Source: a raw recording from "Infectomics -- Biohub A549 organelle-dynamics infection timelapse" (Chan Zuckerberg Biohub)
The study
Live A549 human lung adenocarcinoma cells carrying a fluorescent organelle reporter are imaged in 3D over time on Mantis, a label-free and light-sheet microscope, either uninfected or infected with Zika or dengue virus (MOI 5).

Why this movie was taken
It is one of 12 uninfected control fields (no virus or vehicle added), for comparison with infected wells of the same plate. Nobody chose it for what it shows, so it may be uneventful. Top panel: fluorescence; green = G3BP1 (cytosolic; gathers in stress granules), magenta = mCherry viral infection sensor. From general knowledge, not the record, such sensors are anchored in the endoplasmic reticulum and move into the nucleus when cut by viral protease. Bottom panel: label-free phase, same field, one plane. 0.190 µm per pixel; 22 frames, 27.8 min apart, 5 to 14.73 h after the other wells were infected. Fluorescence is a projection that may not span the cells' whole depth, reduced in size, gamma 0.7, fixed contrast; the brightest parts can saturate. Bleaching, drift and focus are uncorrected. Fields of one well may overlap.

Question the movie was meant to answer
Without virus, how do G3BP1 distribution, sensor location and cell shape, movement and number behave over about 10 h?

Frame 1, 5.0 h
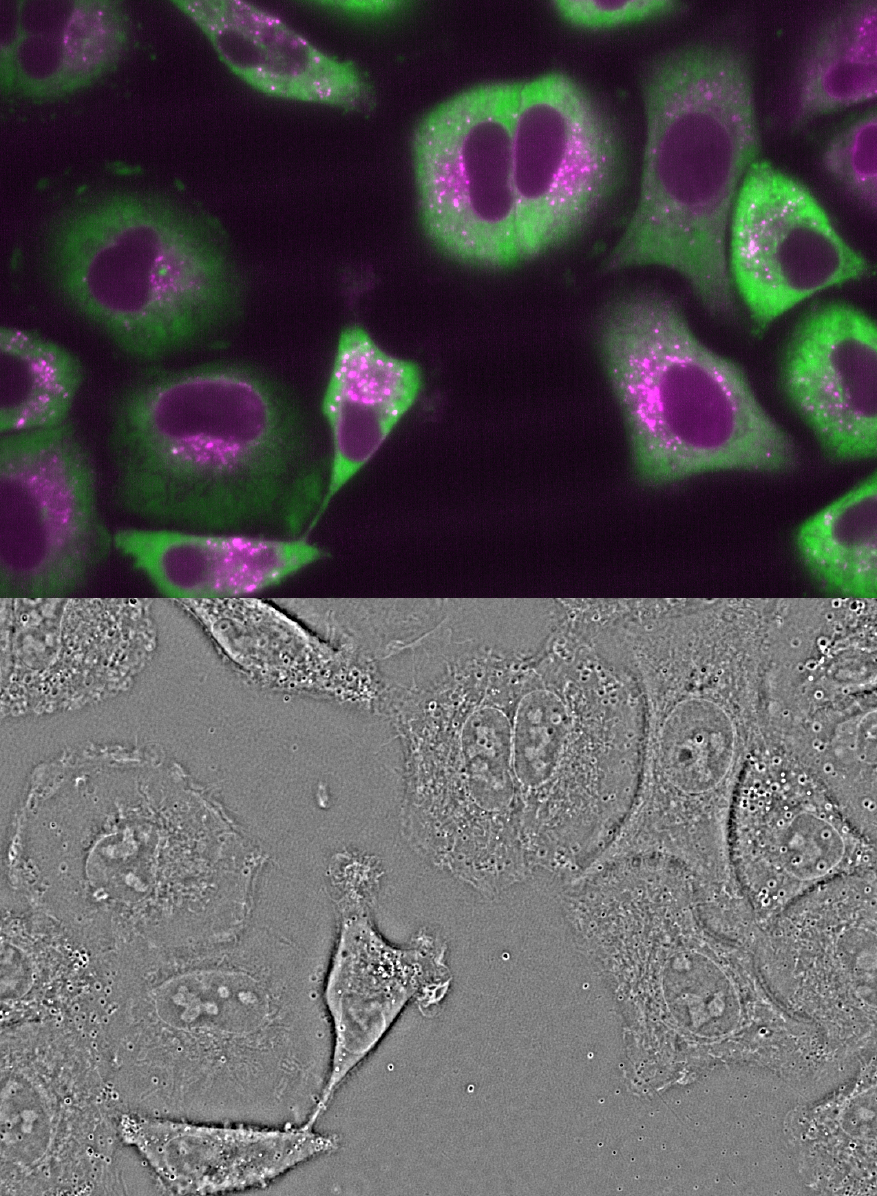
These A549 cells are lung adenocarcinoma epithelial cells growing below confluence, with open substrate to crawl into. G3BP1 is an RNA-binding protein that normally stays dispersed in the cytosol. When stress stalls translation, it condenses with untranslated mRNA into stress granules, a response flaviviruses are known to interfere with. The mCherry sensor should stay outside the nucleus until viral protease cuts it, so these virus-free cells define the baseline for both readouts.

The cells now look unstressed: G3BP1 fills the cytoplasm almost evenly and is excluded from nuclei. The upper spread cell has one compact G3BP1 dot in its nuclear indentation, perhaps near the centrosome, but a lone dot is unlike a field of stress granules. G3BP1 brightness varies between cells, probably through both expression and thickness, since some widely spread cells are dim. The sensor clusters in puncta beside the nucleus, perhaps ER-derived or lysosomal deposits, as mCherry resists lysosomal degradation. Nuclei also carry a weak, even sensor signal, so some nuclear mCherry exists without infection and only a rise above it would be informative.

Phase shows intact nuclei with prominent nucleoli. One wedge-shaped cell in the gap is polarised, with two ruffled protrusions opposite a thin tail reaching a neighbour, as expected of a migrating cell. Two cells with closely apposed nuclei and mirror-image puncta, separated by a faint seam, may be sisters.

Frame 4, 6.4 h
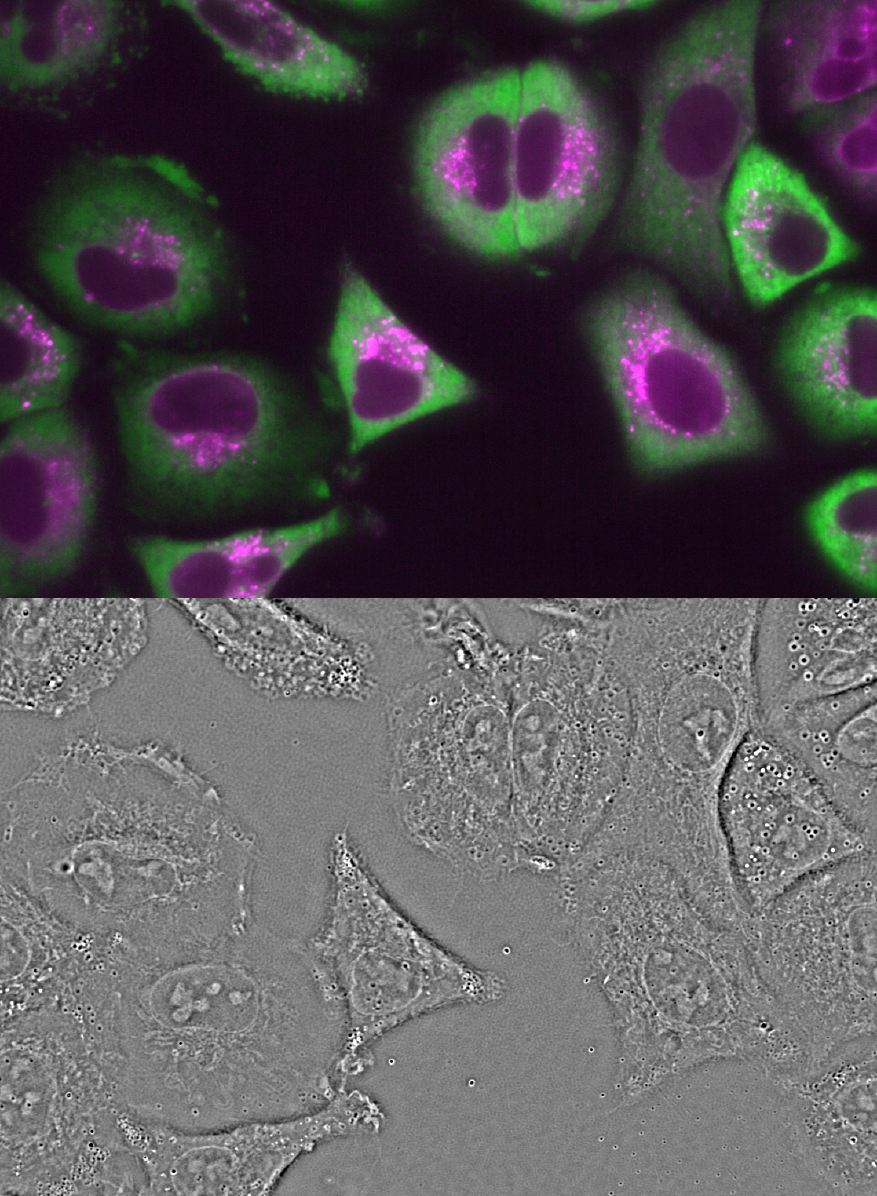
The wedge-shaped cell is remodelling its protrusions rather than travelling steadily. Its two ruffles first withdraw, one re-forms at the tip by 5.9 h while the tail thickens against the neighbour, and by 6.4 h the tail has shortened and the cell has spread into a broad triangle. Its nucleus flattens with it, its outline roughly doubling from about 60 to 115 µm², but moves only modestly, with sensor puncta still on the side away from the tail. Probably actin-driven protrusions probe the substrate while myosin contraction and adhesion release pull in the rear.

The large spread cell above it barely moves, but its nucleus rotates and deforms into a crescent around the puncta, perhaps under cytoskeletal forces. Its single G3BP1 dot stays in the nuclear hollow, as a centrosome-linked body would. G3BP1-bright flaps at its margin match ruffles in phase, so they are probably folded cytoplasm rather than stress granules.

The presumed sisters now have a straighter, sharper boundary, which favours two separate cells over one binucleate cell. G3BP1 otherwise stays diffuse and nuclear sensor signal does not clearly rise, so this active reshaping occurs without an obvious stress or infection-like signal.

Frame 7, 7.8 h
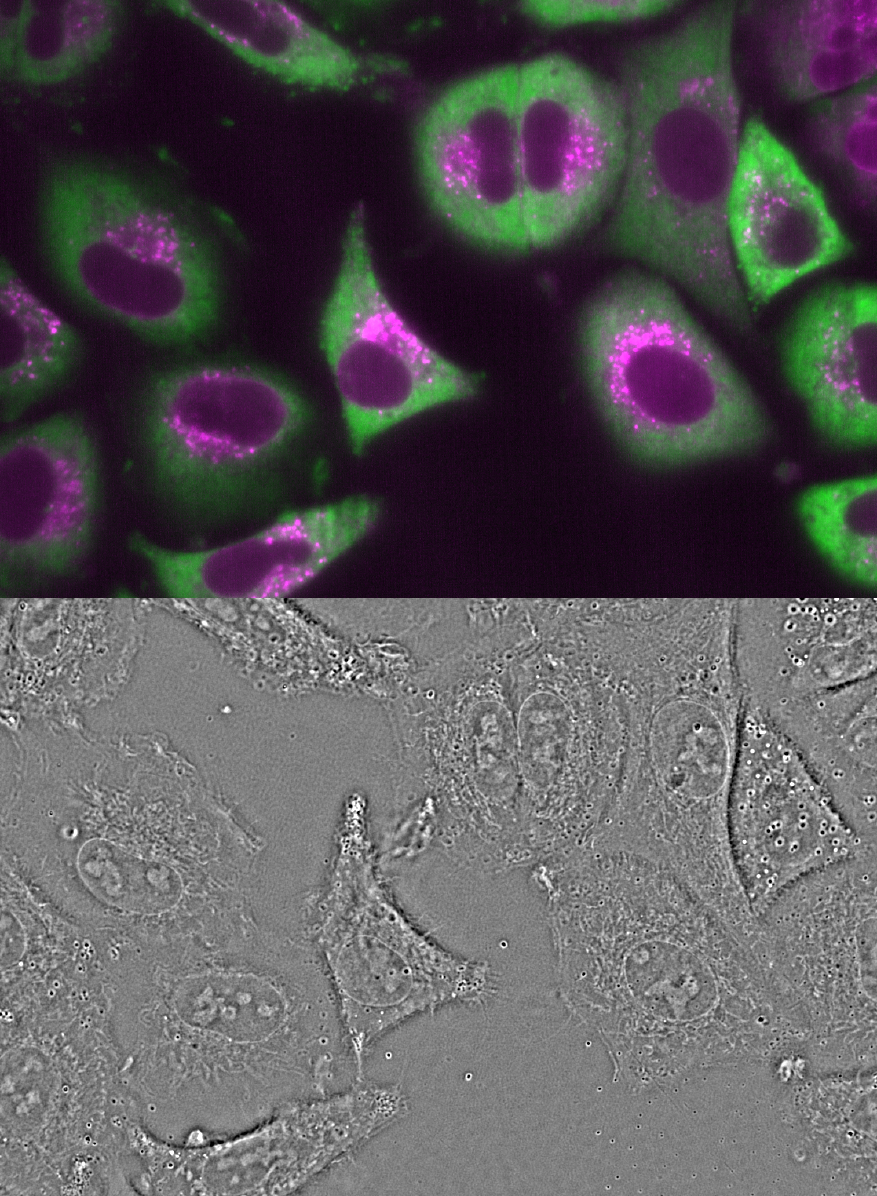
The wedge-shaped cell is trying out directions rather than committing to one. Its upper arm shortens and blunts by 7.3 h while the arm facing open substrate lengthens. By 7.8 h this reverses, with a long thin upper process and a shorter, fan-like second arm. The nucleus hardly moves, as if the arms compete for actin and membrane and neither holds adhesions firmly enough to pull the body along.

The elongated cell below it turns its pointed tip into a broad, folded front, probably a new lamella. Its apparently separate nuclear lobes now look joined, favouring one lobed nucleus over two.

The neighbouring large spread cell keeps its outer margin in place in phase, while its visible G3BP1 narrows around the nucleus. Its lamella has therefore probably thinned or left the imaged depth rather than retracted; a depth shift would also explain sensor puncta appearing around more of the nuclear rim. The crescent nucleus above it becomes a shallower bean, so that deformation is at least partly reversible.

G3BP1 stays diffuse apart from the single dot beside that bean-shaped nucleus, nuclear sensor signal stays low and no cell divides.

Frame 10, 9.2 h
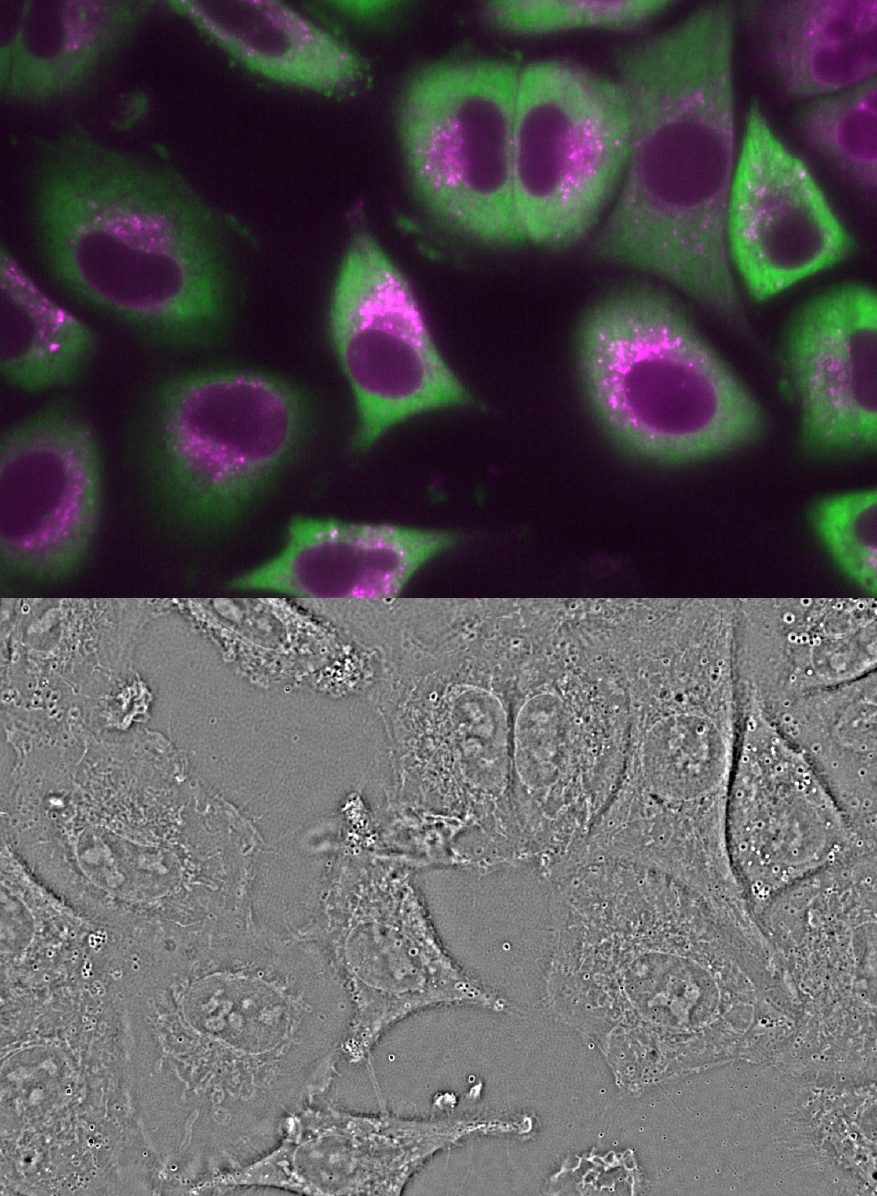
The wedge-shaped cell and the elongated cell below it are probably pulling on each other through a shared contact. The wedge cell's arm into open substrate lengthens and ruffles by 8.2 h, then collapses by 8.7 h, leaving thin fibres as its body compacts. Its tail is then drawn into a fine, straight strand, and the lower cell peaks where the strand meets it, as expected of a contact under tension. By 9.2 h the strand is thin, that peak has flattened and the wedge cell has regrown a pointed arm.

The elongated cell, unlike the wedge cell, makes real progress: its nucleus shifts more than half its own length, mostly between 8.2 and 8.7 h, and its rear follows. Its broad front has narrowed into a long process, so the lamella suggested earlier did not last.

The presumed sisters spread apart slightly, with notches where their seam meets the margin, further favouring two cells. G3BP1 remains diffuse and nuclear sensor signal low, even during abrupt contraction.

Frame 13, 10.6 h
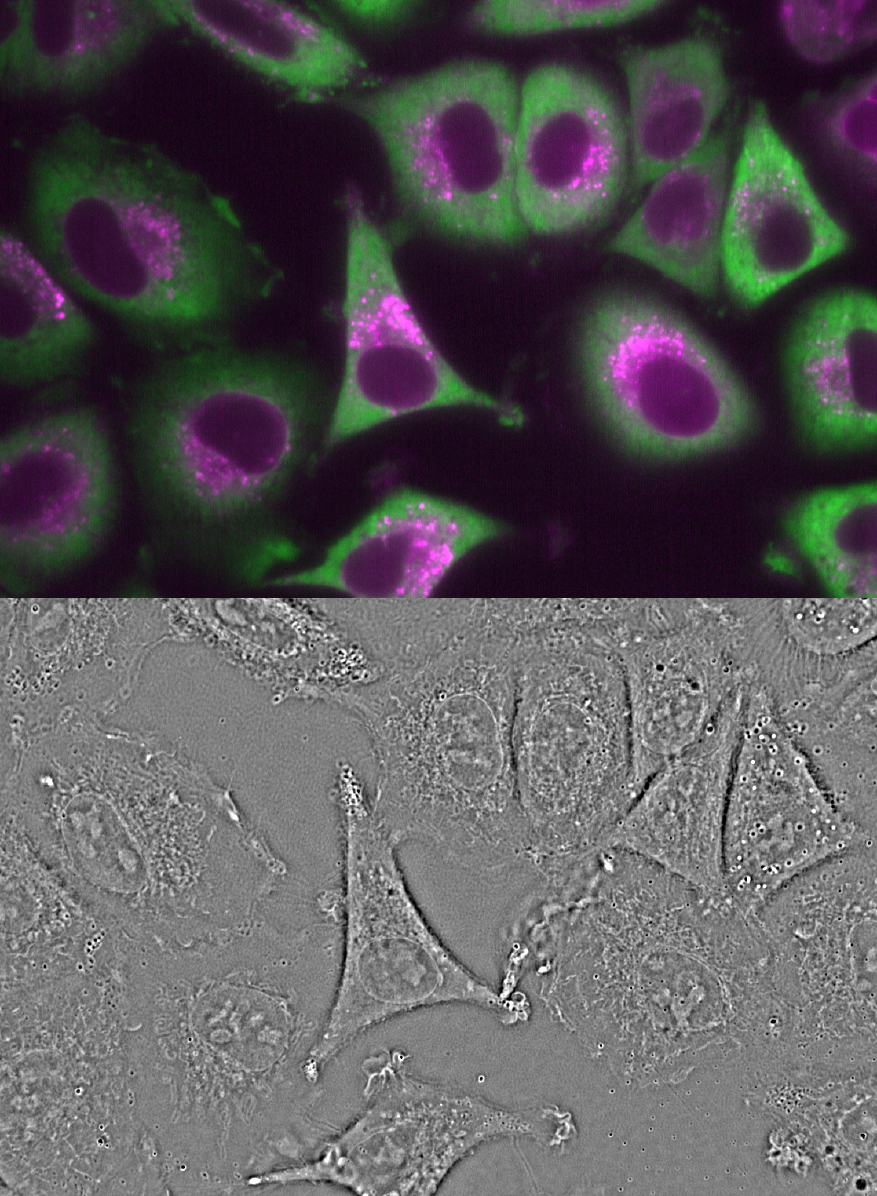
The dim, spread cell beside the presumed sisters divides, giving this field its first visible mitosis. At 9.2 h it still has an intact interphase nucleus. By 9.6 h it has pulled in its margins without rounding, and its nuclear outline is gone. Two dark patches excluding both reporters lie about 6 µm apart on its long axis, probably separating chromosomes, since the two round daughters at 10.1 h lie along that same axis. By 10.6 h they have flattened, with re-formed nuclei and a sharp boundary between them. A second, sensor-bright cell at the field edge has meanwhile lost its nuclear outline and pulled back on retraction fibres, so it is probably entering mitosis too.

Sensor puncta scatter through the first mitotic cell, so both daughters probably inherit some. Both daughters' nuclei carry about a fifth more sensor than the mother's, perhaps from mCherry taken up as the envelope re-formed or from overlying puncta. This is small beside the bright nuclei of a dengue-infected well of the same plate, but could blur a weak early signal. G3BP1 shows no clear granules; the daughters' dimness at 10.1 h may partly reflect rounding out of the imaged depth.

The wedge cell has lost its strand to the lower cell and stretches into three points, its nucleus barely displaced.

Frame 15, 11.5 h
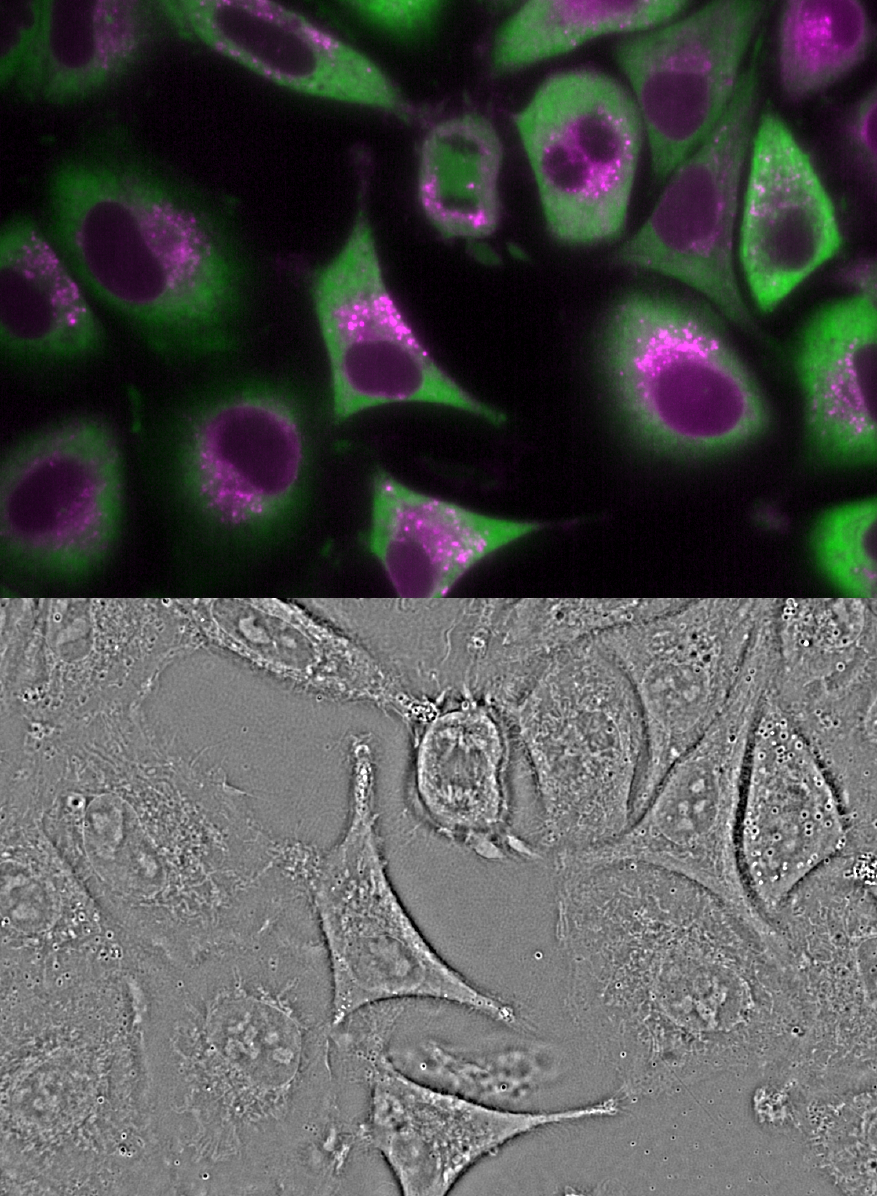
One of the presumed sisters now divides, fast: its nucleus still excludes G3BP1 as a smooth oval at 11.0 h, yet by 11.5 h the cell has rounded into anaphase. Two chromosome bands lie near opposite ends, with fibrous spindle texture between them in phase and thin retraction fibres holding the margin. G3BP1 fills the midzone while the sensor stays outside it, as expected if G3BP1 is soluble and spindles exclude membranes. Most puncta sit toward one pole, so inheritance may be unequal.

The other sister stays spread, but its nucleus looks split by a sensor-rich cleft and its outline fades in phase. It may be deforming or entering mitosis. Separate behaviour rules out one binucleate cell. Both sisters dim sharply for G3BP1 at 11.0 h, but some non-dividing neighbours dim too, so imaged depth probably contributes.

The edge cell leaves mitosis: its margin blebs at 11.0 h, and by 11.5 h it has respread with a re-formed nucleus. Only one daughter is in view.

The earlier daughters stretch alongside each other, and their nuclear sensor excess falls. The elongated cell pulls in its rear and tapers, while the wedge cell again regrows its upper process. G3BP1 forms no clear granules.

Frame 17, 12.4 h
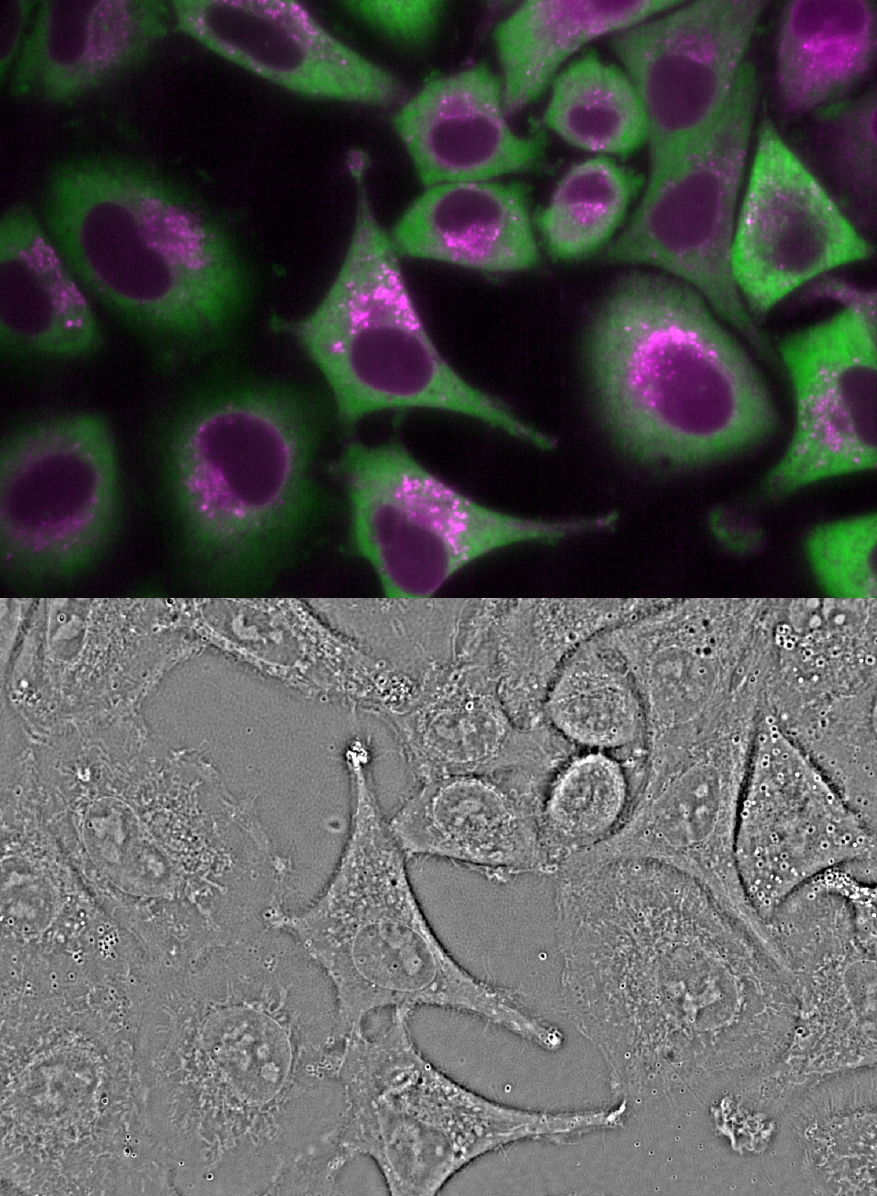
The two presumed sisters both pass through mitosis, the second about half an hour behind the first. The first has two daughters with re-formed nuclei by 11.9 h, which flatten by 12.4 h. The second rounds up by 11.9 h, with dark material around a G3BP1-filled centre, probably a chromosome ring seen near the spindle axis. By 12.4 h it too has split into two bodies with closed nuclei, still rounder than the first pair; whether any bridge between them has been cut cannot be seen. Its cleft nucleus at 11.5 h was therefore probably entering mitosis. This near-synchrony favours sisterhood, from a division about one cycle ago, though chance remains possible.

The first pair's lower daughter carries more sensor puncta, supporting unequal inheritance. G3BP1 brightens again as the daughters flatten without forming granules, so the mitotic dimming was probably geometric rather than protein loss.

The wedge cell extends its arm into open substrate, and the elongated cell's upper edge reaches its base again, renewing close contact.

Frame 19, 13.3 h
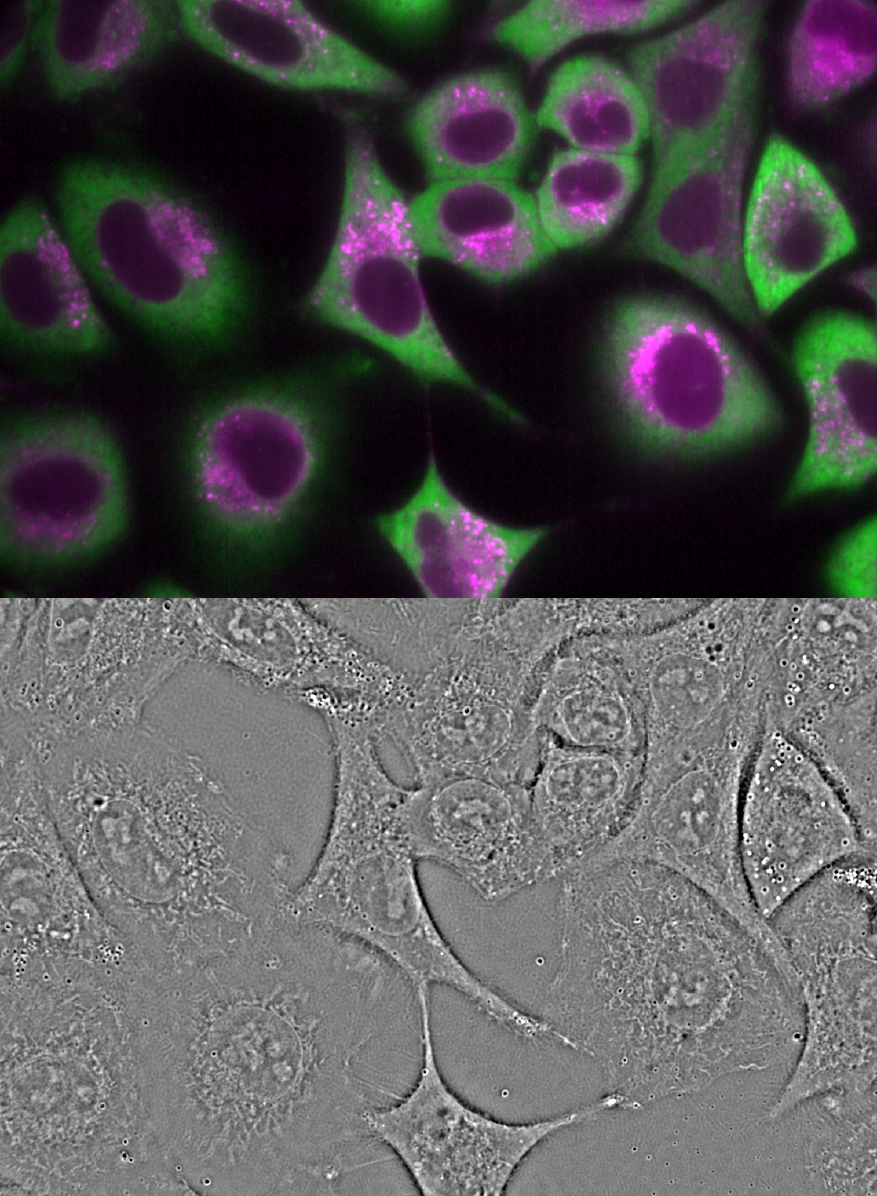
The wedge cell finally moves its body rather than only testing directions. Its upper process reaches the tail of the elongated cell above by 12.9 h, then widens, while its flank presses against the first pair's lower daughter. The nucleus advances by most of its own length toward these neighbours. Contact with one or both probably gave this arm the firm anchorage the others lacked. The arm into open substrate now thins and loses G3BP1 at its end, so it is becoming a trailing tail.

The renewed contact with the lower elongated cell narrows to a peak and then a fine strand as the two bodies separate. The lower cell again peaks beneath it, repeating the earlier sign of tension. Its side arm thins too, and G3BP1 brightens as the body compacts, probably through thickness.

All four daughters spread and meet along narrow seams. Sensor streaks crossing the second pair's nuclei probably mark membrane folds left by envelope reassembly, not cleaved reporter. G3BP1 shows no clear granules.

